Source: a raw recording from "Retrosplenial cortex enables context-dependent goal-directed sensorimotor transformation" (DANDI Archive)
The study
Thirsty head-fixed mice learn to lick for water within 1 s of a 3 ms deflection of one whisker, rewarded in only one of two background noises (alternating every 20 trials); licking after a tone is always rewarded. The authors ask how context changes the flow of cortical activity from sensation to movement.

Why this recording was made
It is one of many sessions imaging left dorsal cortex through the cleared skull, in calcium-indicator or calcium-insensitive control mice. Here awake male mouse PB173 has jRGECO1a (line inferred; brighter means more population calcium, but blood volume also alters brightness). One dF/F panel: anterior right, lateral up, midline along the bottom; top right is outside the brain. Pink noise, whisker not rewarded. Whisker deflections: 2.9 s (first lick about 3.3 s), 13.0 s (no lick response), 21.0 s (first lick about 21.3 s); no water. No-stimulus trial: 28.5 s, no lick response. Other movements are unlisted. 200 frames, 0-29.85 s, each averaging 15 raw frames (about 0.15 s); 27.8 µm pixels, enlarged 2x. Each pixel's 25th percentile is subtracted; scale -3.9% to +9.0%; no haemodynamic, motion or bleaching correction applied here. Single cells are not resolved.

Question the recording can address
Does cortical fluorescence change around the whisker deflections, licks or no-stimulus trial, or at other times, and where and when?

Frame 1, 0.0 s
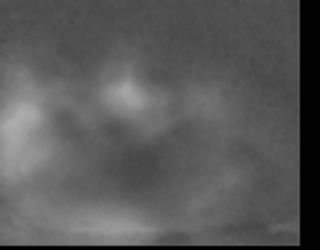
The dorsal cortex of an awake mouse is a sheet of interconnected sensory, motor and association areas. jRGECO1a brightens as calcium enters active neurons, so each patch reports the pooled activity of many cell bodies and their processes, with blood volume mixed in. From other work, a whisker deflection reaches the contralateral barrel cortex through brainstem and thalamus within tens of milliseconds, then engages secondary somatosensory and whisker motor cortex; if the mouse licks, frontal and orofacial motor areas join in. Here the pink noise means whisker licks earn nothing, so the deflections test how far sensory activity travels toward movement when context says to withhold.

About 2.9 s before the first deflection, the cortex is already active in patches, a few percent above its own low baseline. Activity is strongest in a compact lateral focus, probably in somatosensory cortex, in a broad posterior territory, probably visual, and along the posterior midline, where retrosplenial cortex lies. Most lateral and frontal cortex, and a medial region between these patches, sits near baseline. With no scheduled stimulus yet, this pattern probably reflects spontaneous activity or unlisted whisking or other movement; a single frame cannot separate these, or exclude a haemodynamic contribution.

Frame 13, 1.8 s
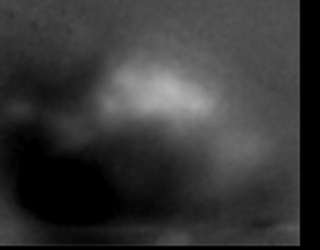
The cortex reorganises its activity about a second before any whisker deflection, so the change comes from internal state or unlisted movement rather than the stimulus. Probable visual cortex first brightens to a peak near 0.3 s, roughly 7% above its baseline, then declines over about a second while smaller lateral patches come and go, one of them in probable barrel cortex. Between 1.5 and 1.8 s the pattern flips: a lateral band, probably somatosensory, rises to about 5%, with a weaker patch anteromedially, probably in motor cortex, while posteromedial cortex, including retrosplenial territory, drops below the display's -3.9% floor.

The lateral rise fits somatosensory and motor populations recruited together, perhaps by whisking or another body movement. The posterior drop takes about 0.15 s. That is too quick for blood volume, and no vessel outlines sharpen as they would if the brain shifted. jRGECO1a can fall this fast: its half-decay in the cells of transgenic mice averaged 110-180 ms (PMC6181368). A brief shared pause in posterior firing is therefore the likeliest reading, zero here being each spot's 25th percentile rather than silence.

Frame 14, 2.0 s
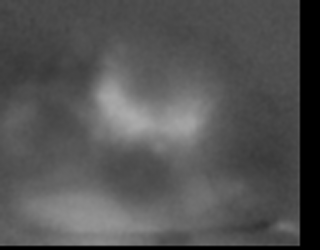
Posteromedial cortex, including retrosplenial territory, rebounds within one frame, from below the -3.9% floor to about 3% above baseline, still nearly a second before the whisker deflection. Meanwhile the single lateral focus, probably somatosensory, breaks up: its centre falls from about 5% to 1-2%, leaving two patches of 4-5% along its medial side, one posterior and one anterior. The weak patch in probable motor cortex also fades.

A renewed burst of firing could produce a posterior rise this fast, and the medial displacement could reflect activity spreading between neighbouring body-map regions. The posterior dip and rebound within 0.3 s fit a population whose cells pause and resume together. In other awake mice, bouts of roughly 5 Hz oscillation link visual and retrosplenial cortex (PMC12894671), although frames of 0.15 s cannot resolve such a rhythm. Vessel outlines barely change, so brain movement is a weaker explanation, and blood volume is too slow for a swing of this speed.

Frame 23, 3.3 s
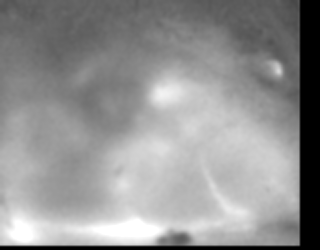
Sensorimotor cortex swings from quiet to active before the whisker moves, then the whole dorsal cortex brightens after it moves and before the lick. At 2.1-2.3 s a trough crosses lateral somatosensory and frontal cortex, reaching the -3.9% floor anterolaterally. By 2.6 s an anterolateral band, probably including tongue and jaw motor cortex, has rebounded to 4-5%. No stimulus has arrived, so later frontal activity cannot all be assigned to the deflection.

The deflection comes at 2.9 s, and by 3.0 s a compact focus appears in probable barrel cortex, whisker-area signal rising from near 0% to 3-4%. Its place and timing fit whisker input arriving through thalamus, although one trial amid spontaneous foci cannot prove it.

At 3.2 s, before the first lick at about 3.3 s, signal jumps across medial and frontal cortex: whisker motor cortex rises from about 2% to 6-7% and anterolateral motor cortex to 5-6%. Spread of whisker-evoked firing, preparation to lick or an already starting movement could produce this. By 3.3 s a lateral focus near 8%, probably tongue and jaw somatosensory cortex, joins as licking begins. Vessel outlines sharpen in both frames, so motion inflates the jump and the saturated midline is unreliable.

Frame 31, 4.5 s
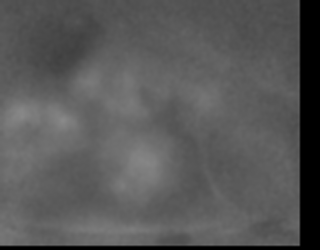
After the first lick, activity moves out of the widespread sensorimotor response and concentrates in a medial patch, probably limb or trunk sensorimotor cortex. The lateral focus and the frontal signal fade between 3.5 and 3.8 s, while this patch, already near 6% when the cortex brightened at 3.2 s, passes the 9% ceiling and stays there at 3.9 s. Its anterolateral extension fits neighbouring limb areas in the body map, making mouth cortex the likelier identity for the earlier lateral focus. The mouse probably made an unlisted limb or postural movement, although a later phase of the lick response is possible.

The patch saturates from about 0.7 to 1.0 s after the deflection, too late to be the first sensory volley. It falls to roughly 4-5% by 4.3 s and 2-3% by 4.5 s, more slowly than jRGECO1a need release calcium, so firing probably tapers off. A simultaneous drop across medial cortex between 4.3 and 4.5 s, as vessel outlines soften, suggests that motion also contributes. Weak posterior patches, perhaps visual, outlast it.

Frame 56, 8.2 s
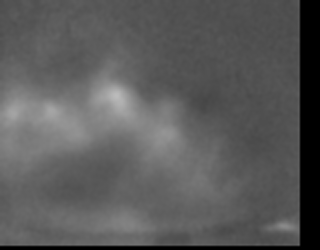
With no stimulus scheduled, the cortex passes through flickering troughs and then activates again by itself, first posteriorly and later across sensorimotor areas. Somatosensory patches linger at 2-4% around 5.0 s, while posterior cortex twice drops to about -3%, at 5.0 and 5.4 s, recovering within 0.15-0.3 s each time. By 5.6-5.7 s the dip has moved to lateral sensorimotor cortex, near -2%, with medial cortex at or above baseline. These brief regional dips probably reflect shared pauses in firing, too fast for blood volume.

Probable visual cortex brightens from 5.9 s to nearly 7% at 6.3 s. By 7.1 s it has faded and a compact focus lies in front of it, in probable barrel cortex, which peaks near 6% at 7.4 s with no whisker deflection. Activity nearly vanishes at 7.7 s, then returns at 8.2 s as a chain from visual patches through the barrel region (5-6%) to a weaker anteromedial band, probably limb and motor cortex.

Such posterior-to-anterior sequences fit spontaneous activity spreading through corticocortical connections, but unlisted whisking or arousal changes could also drive them. A barrel focus this strong without a deflection shows why single-trial responses are ambiguous.

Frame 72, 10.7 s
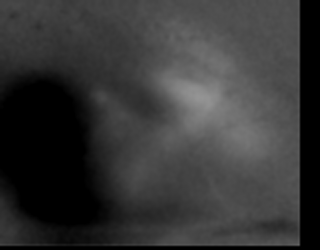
Without any whisker deflection, somatosensory cortex fires a large coordinated burst, then posterior cortex flickers into a deep trough. The posterior-to-anterior chain first weakens at 8.7 s. A focus in somatosensory cortex at 8.9 s then lengthens by 9.0 s into a band, probably spanning whisker and limb areas, of about 8% that extends weakly toward motor cortex. At 9.2 s the whisker end has collapsed while the anteromedial end stays bright, and by 9.4 s both are near baseline, as if a brief synchronous burst, spontaneous or tied to unlisted movement, spread forward and ended.

Posterior cortex does not sink smoothly. Probable visual and retrosplenial territory drops to about -3% at 9.6-9.8 s, partly recovers at 9.9 s, dips again at 10.1-10.2 s, recovers at 10.4 s and reaches the -3.9% floor at 10.7 s. Meanwhile a lateral sensorimotor patch and weaker frontal activity reach 2-4%, so the whole cortex is not dimming.

The smooth, regional edge and unchanged vessel outlines make brain motion unlikely, and the repeated recoveries are too fast for blood volume. Posterior cells probably pause and resume together, with slower blood changes able to alter only the underlying level.

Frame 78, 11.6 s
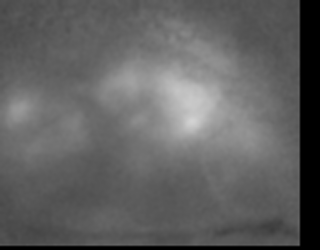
Sensorimotor cortex starts a new burst about 1.7 s before the next deflection, and activity appears more posteriorly as it grows. The lateral sensorimotor patch first fades from 3-4% to near baseline by 10.9 s. It then brightens to about 4% at 11.3 s and 6-7% by 11.6 s in probable tongue and jaw cortex, with weaker frontal recruitment. A posterior arm, perhaps in barrel cortex, joins at 11.4 s, and patches in probable visual cortex reach 2-4% by 11.6 s. This order, opposite to that at 8.2 s, fits corticocortical spread or shared drive from unlisted movement or arousal.

Posteromedial cortex rebounds from beneath the floor to about 2% at 10.8 s. The lateral posterior trough lightens with it, deepens again to about -3% at 10.9 s, then recovers over some 0.5 s. The first swings are too fast for blood volume and occur without sharper vessel outlines, so visual populations probably resume firing, pause once more and then recover as the sensorimotor burst begins.

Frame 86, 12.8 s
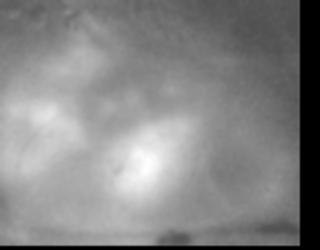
Sensorimotor cortex finishes one burst and starts a larger, more medial and posterior one, all before the 13.0 s deflection. The lateral burst shifts within itself: at 11.7 s its anterior focus dims as its posterior arm, perhaps barrel cortex, brightens. The anterior focus then recovers to 7-8% at 12.0 s, and the whole territory falls to about 2-3% by 12.3 s.

By 12.6 s a medial patch, probably limb or trunk cortex, reaches 6-7%, alongside a posterolateral patch, probably auditory cortex, at over 4%. By 12.8 s the medial patch reaches nearly 9% and probable visual cortex about 7%. An unlisted body movement with raised arousal would explain this joint recruitment, with the auditory patch perhaps driven by sounds or movement signals. Resemblance to the patch near 3.9 s, now without a preceding whisker stimulus, shows that a limb or postural movement alone could recruit this patch, though it does not exclude a late lick response there.

Much of posterior and medial cortex also rises 2-3% together, but vessel outlines hardly change, so raised firing, rather than brain displacement, probably explains most of it. The coming deflection therefore meets an already active cortex.

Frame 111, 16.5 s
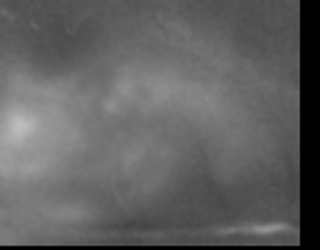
The whole dorsal cortex brightens again just after the 13.0 s deflection, this time without a lick, so this broad activation does not depend on licking. The medial limb or trunk patch first halves, from nearly 9% at 12.8 s to about 4% at 13.1 s, as a small focus in probable barrel cortex sharpens; it was faint beforehand, so whisker input can only have added to it. At 13.2 s whisker motor cortex jumps from about 3% to 6-7% and retrosplenial territory from 4% to 8%, with a frontal signal near 5%. A lateral focus, probably mouth cortex, follows at about 8%.

The abrupt vessel outlines at 13.2 s suggest that the deflection startled the mouse or prompted an unlisted movement. They persist to 15.3 s, so displacement inflates some signals. The medial patch saturates at 13.5-14.0 s and fades to 1-2% by 16.5 s, as firing tapers. The fast troughs of earlier seconds are absent from 13.4 to 15.4 s. In other mice, slow membrane fluctuations of barrel-cortex excitatory cells shrink during whisking (PMC10263341), so the cortex has probably entered an active state.

Probable visual cortex then bursts from 15.6 s to the 9% ceiling at 15.9 s without a scheduled stimulus, falling to 5-6% by 16.5 s.

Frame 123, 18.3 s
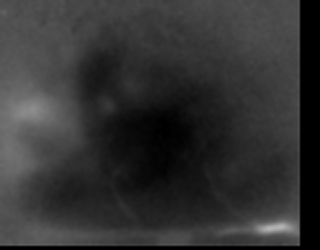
The cortex returns to bursts and deep troughs with no scheduled stimulus, and the trough moves from posterior to sensorimotor areas. Probable visual cortex falls from about 5-6% to a small remnant near 1% at 16.8 s, while neighbouring posteromedial cortex drops to about -3% for a single frame. Somatosensory cortex stays near or above baseline, with a weak focus of about 2%, perhaps in barrel cortex, at 17.1 s.

A somatosensory focus reaches about 4% first, at 17.9 s. Visual cortex follows at 18.0 s and peaks near 7% at 18.2 s, ending at a sharp anterior border that fits a visual-area boundary, while the cortex in front of it darkens. By 18.3 s the somatosensory focus has gone, visual cortex has dropped to about 2-3%, and medial limb or trunk cortex is near the -3.9% floor.

Synchronous firing followed by shared quiet, as in other recordings of resting mice, could explain this alternation. The drops of several percent within 0.15 s are within reach of jRGECO1a in transgenic mice and come without sharper vessel outlines, so reduced firing is likelier than motion. The active state that followed the last deflection has probably ended.

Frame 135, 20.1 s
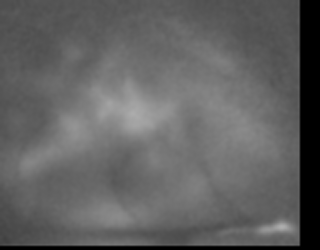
The cortex passes through two deep troughs and rebuilds activity from its posterior and frontal edges toward its somatosensory centre, about 0.9 s before the next deflection. Between 18.3 and 18.6 s the first trough engulfs probable visual cortex, which falls below the -3.9% floor with neighbouring posteromedial and barrel territory, while frontal cortex rises to about 2%. By 18.9 s most territory has recovered except a lateral somatosensory patch. At 19.1 s a second trough then covers somatosensory, limb and frontal cortex at -2% to -3% and deeper in its centre, sparing posterior cortex, and within 0.15 s the anterolateral part rebounds above baseline. Probable lateral visual cortex peaks near 6% at 19.2 s; activity then broadens there and, by 20.1 s, forms a chain into somatosensory cortex at 4-5%, with weak frontal activity.

A pause in shared firing, followed by renewed excitation through corticocortical or thalamic connections, could produce this order. The two troughs take different territories, as local populations pausing in turn would. Vessel outlines do not sharpen in either, and the 25th percentile is not a silent level, so the dark areas need not mean complete silence.

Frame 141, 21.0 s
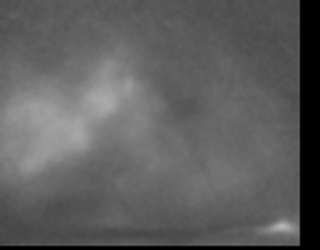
Activity moves from somatosensory to frontal cortex and then restarts posteriorly as the whisker is deflected at 21.0 s. Somatosensory cortex peaks near 5-6% at 20.3 s while probable lateral visual cortex dips below baseline. At 20.4 s the burst contracts to a compact focus in probable barrel cortex, as sharp as any around the deflections though no whisker has been moved by the experimenter. By 20.6 s the burst has given way to a small trough, and an anterolateral frontal band, probably including orofacial motor cortex, has risen to about 4%. Corticocortical projections could relay such a wave, although unlisted whisking could also drive it. Like the band at 2.7 s, it precedes the deflection, so it is not a whisker response.

Probable visual cortex recovers from 20.6 s and broadens to about 4% at 21.0 s, joined by a focus of 4-5% perhaps in barrel cortex. That focus is already forming at 20.9 s, so whisker input may add to it but did not start it. Frontal cortex has meanwhile dropped towards 1%, leaving it relatively quiet about 0.3 s before the first lick.

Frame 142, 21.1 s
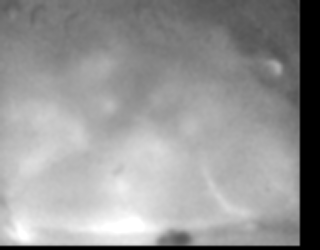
The whole dorsal cortex brightens at once within about 0.15 s of the deflection, roughly 0.2 s before the first lick. Medial limb or trunk cortex climbs from about 2% to 7%, posteromedial cortex, including retrosplenial territory, from near baseline to 5-6%, whisker motor cortex from 1% to 6% and anterolateral motor cortex from about 1% to 5%; lateral cortex rises less.

This is the third deflection with the same sequel, after 3.2 and 13.2 s. Each time the broad rise comes before any lick, and at 13.2 s no lick followed, so it belongs to the deflection or to a movement the deflection prompts rather than to licking. In a related whisker-to-lick task, activity passed from whisker somatosensory cortex to whisker motor cortex and then widely over dorsal cortex (PMC8285666), and such a spread could contribute. Here the probable barrel focus hardly grows: the broad patch around it narrows to a small spot, still 4-5%, as its surroundings rise. Sharp vessel outlines and a saturated midline appear in the same frame, so brain displacement, as whiskers, jaw or body start to move, probably inflates much of this rise.

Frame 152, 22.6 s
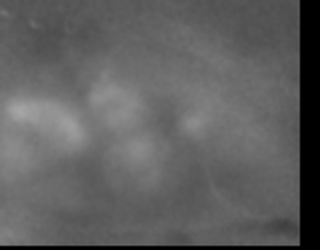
Activity passes from lateral and frontal sensorimotor cortex to a medial patch, repeating the order seen after the first lick trial. At 21.5 s, about 0.2 s after the first lick, a compact lateral focus, probably mouth cortex, reaches about 8% beside a frontal band of 5-6%; it was already forming as licking began at 21.3 s. By 21.6 s this focus dims while probable limb or trunk cortex jumps from about 6% to the 9% ceiling, even as the motion-linked midline brightness and vessel outlines fade. That opposition makes real population firing likely.

The patch stays near the ceiling at 21.9 s, extends toward probable forelimb cortex, then falls to 2-3% by 22.6 s. This is slower than jRGECO1a requires, so firing probably tapers rather than stops. Licking probably leads into a postural or limb movement, or its sensory feedback.

By 22.6 s an arc in probable visual cortex, about 4%, and weaker somatosensory foci remain.

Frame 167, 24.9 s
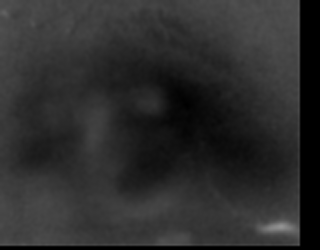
Without a scheduled stimulus, the cortex swings between opposed sensorimotor and posterior states. A lull at 23.1 s deepens at 23.3 s into a brief posteromedial and sensorimotor trough of about -2%. At 23.4 s a compact lateral focus, probably whisker or mouth somatosensory cortex, reaches about 5%. By 23.7 s it has given way to a weaker band extending into frontal cortex, as corticocortical spread would produce. At 24.0-24.1 s much of that territory is at the -3.9% floor, while probable visual cortex reaches 6-7% and, at 24.1 s, retrosplenial territory about 6%. This opposition fits a burst-then-pause in sensorimotor firing alongside posterior recruitment, perhaps at a change in arousal.

The posterior state then collapses within 0.15 s: by 24.3 s retrosplenial territory is below baseline and most visual cortex has faded. At 24.6 s activity forms an arc of about 4% around probable limb cortex, reaching retrosplenial territory. By 24.9 s it has gone and most cortex is below baseline, again deepest anterolaterally. The cells are probably quiet together, because vessel outlines stay faint through these falls and transgenic jRGECO1a can decay this quickly.

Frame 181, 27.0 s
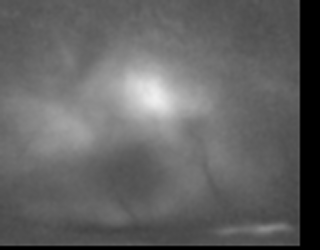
With no whisker deflection, the cortex sinks into its most widespread trough of this stretch, flickers, then rebuilds activity towards lateral somatosensory cortex. At 25.2 s about 70% of the field lies below -2% and frontal-lateral and posterior territories pass the -3.9% floor, sparing a patch near baseline, probably limb cortex. In the next frame, near 25.4 s, posteromedial and retrosplenial cortex leaps to 5-6%, and by 25.5 s it is back at the floor with visual cortex. Most areas recover by 25.7 s, but a somatosensory trough of about -2.5% remains at 25.9 s. At 26.3 s foci of 4-5% appear around it, in probable visual cortex and in tongue and jaw cortex at its anterior border, with a weaker frontal band. At 27.0 s a new focus of about 8% fills much of the former trough, just behind the anterior one.

Shared quiet broken by synchronous firing would fit this sequence, and the posterior swings, about 0.3 s from trough to trough, resemble the brief 3-5 Hz bouts known in visual cortex (PMC12894671), though this sampling cannot define a frequency. Rested cells may be easily re-excited by active neighbours or thalamus, or unlisted whisking could drive the final burst. Vessel outlines change too little to make motion a likely source.

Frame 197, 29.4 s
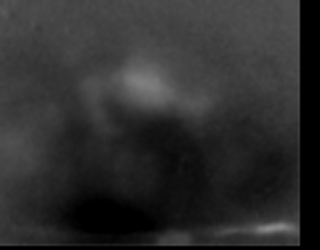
Posterior cortex fires first, then sensorimotor cortex, which starts its burst before the 28.5 s no-stimulus trial begins. The lateral somatosensory focus drops from about 8% to 3% at 27.2 s, rebounds to 4-5% at 27.3 s, and is near or slightly below baseline by 27.5 s. It remains a small trough at 27.8 s while its surroundings brighten, with probable visual cortex at about 7% and retrosplenial territory at 5%. That local burst-then-pause fits recently active cells resting before they fire again.

By 28.2 s visual cortex dips to about -2% as an anterolateral band reaches about 5%. By 28.7 s an arc of about 8%, probably spanning whisker, mouth and forelimb cortex, includes the earlier trough. Without deflection or lick response, corticocortical spread or unlisted movement is a likelier driver. This arc differs from the broad rises after the deflections: whisker motor and retrosplenial cortex stay at or below baseline, and vessel outlines do not sharpen.

The arc falls to about 3% by 29.0 s, a rate jRGECO1a can follow once firing ends. By 29.4 s medial cortex is deeply dim, below the floor in retrosplenial territory. This decline builds over about 1.5 s, so reduced firing and rising blood volume could both contribute, while a lateral focus persists at 2-3%.

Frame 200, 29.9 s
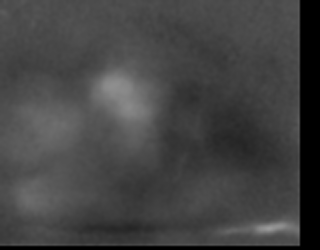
Lateral somatosensory cortex fires one more burst, then activity fades there and rebuilds posteriorly, with no deflection or listed lick. The lateral focus rises from about 3% to 5-6% by 29.6 s, with an anteromedial partner near 4%, perhaps forelimb or mouth cortex. By 29.7 s both have faded, leaving a small focus on the posteromedial edge, and patches in probable visual cortex are growing. By 29.9 s a more posterior somatosensory focus, perhaps barrel cortex, reaches 3-4% while frontal cortex stays below baseline. Local burst-then-pause with re-excitation of neighbouring populations could explain this order.

Medial cortex stays deeply dim until 29.7 s, then recovers by 2-3% within 0.15 s. This is too abrupt for blood volume and comes without sharper vessel outlines, so resumed firing is likelier, whatever slower blood change accompanied the earlier decline.

The recording thus shows broad, sustained rises within about 0.3 s of all three deflections, one of them without a lick. Local barrel and sensorimotor bursts also arise unprompted, so these single trials cannot isolate whisker responses from movement.

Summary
Dorsal cortex links sensory, motor and association areas, and jRGECO1a reports their pooled calcium, here mixed with blood and motion signals. Activity never settled. Before any stimulus, probable visual cortex peaked (0.3 s), lateral somatosensory cortex rose (1.8 s) and brief troughs crossed posterior and frontal cortex (1.8-2.3 s). A probable barrel focus appeared after the first deflection (3.0 s). Signal then spread widely (3.2 s), before the first lick (3.3 s), and a medial patch, probably limb or trunk cortex, saturated (3.6-3.9 s). Unprompted bursts followed, in barrel cortex (7.4 s) and wider somatosensory cortex (9.0 s).

The medial patch rose by itself at 12.8 s and had halved by 13.1 s. The broad rise then recurred after the unanswered deflection (13.2 s), the medial patch saturating until 14.0 s; visual cortex burst at 15.9 s. After the third deflection the cortex brightened broadly again (21.1 s) and the lateral-to-medial sequence recurred (21.5-21.9 s). Between these episodes, sensorimotor and posterior activity alternated in fast troughs (10.7, 18.6, 25.2, 25.5 s) and bursts (27.0, 28.7 s). Corticocortical spread, arousal and unlisted movement could all drive these patterns; their shares are unresolved.

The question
Yes for when and where, only partly for why. Whisker motor and retrosplenial cortex showed their three largest sustained rises about 0.15-0.3 s after the three deflections (3.2, 13.2, 21.1 s). All came before any lick, one came without one, and vessel outlines sharpened each time. They therefore follow the deflection, but whisker-evoked spread, a prompted movement and brain displacement are mixed. Lateral mouth cortex peaked next (3.3, 13.4, 21.5 s), then medial cortex saturated. A focus at the whisker area sharpened or persisted at each deflection, most clearly at 3.0 s, but equal foci arose without one (7.4, 20.4 s). Around the no-stimulus trial a lateral arc rose from 28.2 s, beforehand, while whisker motor and retrosplenial cortex stayed at or below baseline. Large local changes occur at other times (9.0, 12.8, 15.9, 24.1, 25.4, 27.0 s). Three deflections, 0.15 s averaging and uncorrected motion and blood prevent isolating sensory flow; one context cannot show context effects.

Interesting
1. All three deflections, licked or not, were followed by a similar broad rise, then lateral and medial sensorimotor activity. A prompted movement may matter more than licking. Moderate to high confidence in the order, low in the cause: another mouse's two unanswered pink-noise deflections lacked the broad rise, and the medial patch also rose unprompted (12.8 s). Whisker, jaw and limb video with deflection-aligned averages, compared with calcium-insensitive mice, would test it.

2. Fast troughs and rebounds of several percent within 0.15 s filled the undisturbed periods but nearly vanished after the 13.0 s deflection (13.4-15.4 s). This resembles the reduced slow membrane fluctuations of barrel-cortex excitatory cells during whisking (PMC10263341). jRGECO1a half-decay in transgenic mice, 110-180 ms (PMC6181368), makes such falls plausible, vessel outlines did not sharpen with them, and one calcium-insensitive clip showed no comparable swings inside cortex. Moderate confidence that they are largely neural; faster sampling with pupil and whisker video would show whether they form a rhythm.

3. A somatosensory focus burst (27.0 s), became a trough while its surroundings brightened (27.5-27.8 s), and joined the next burst (28.7 s). Local fatigue or inhibition might make populations take turns. Low to moderate confidence; electrode recordings there, during matched bursts, could show whether firing really pauses.

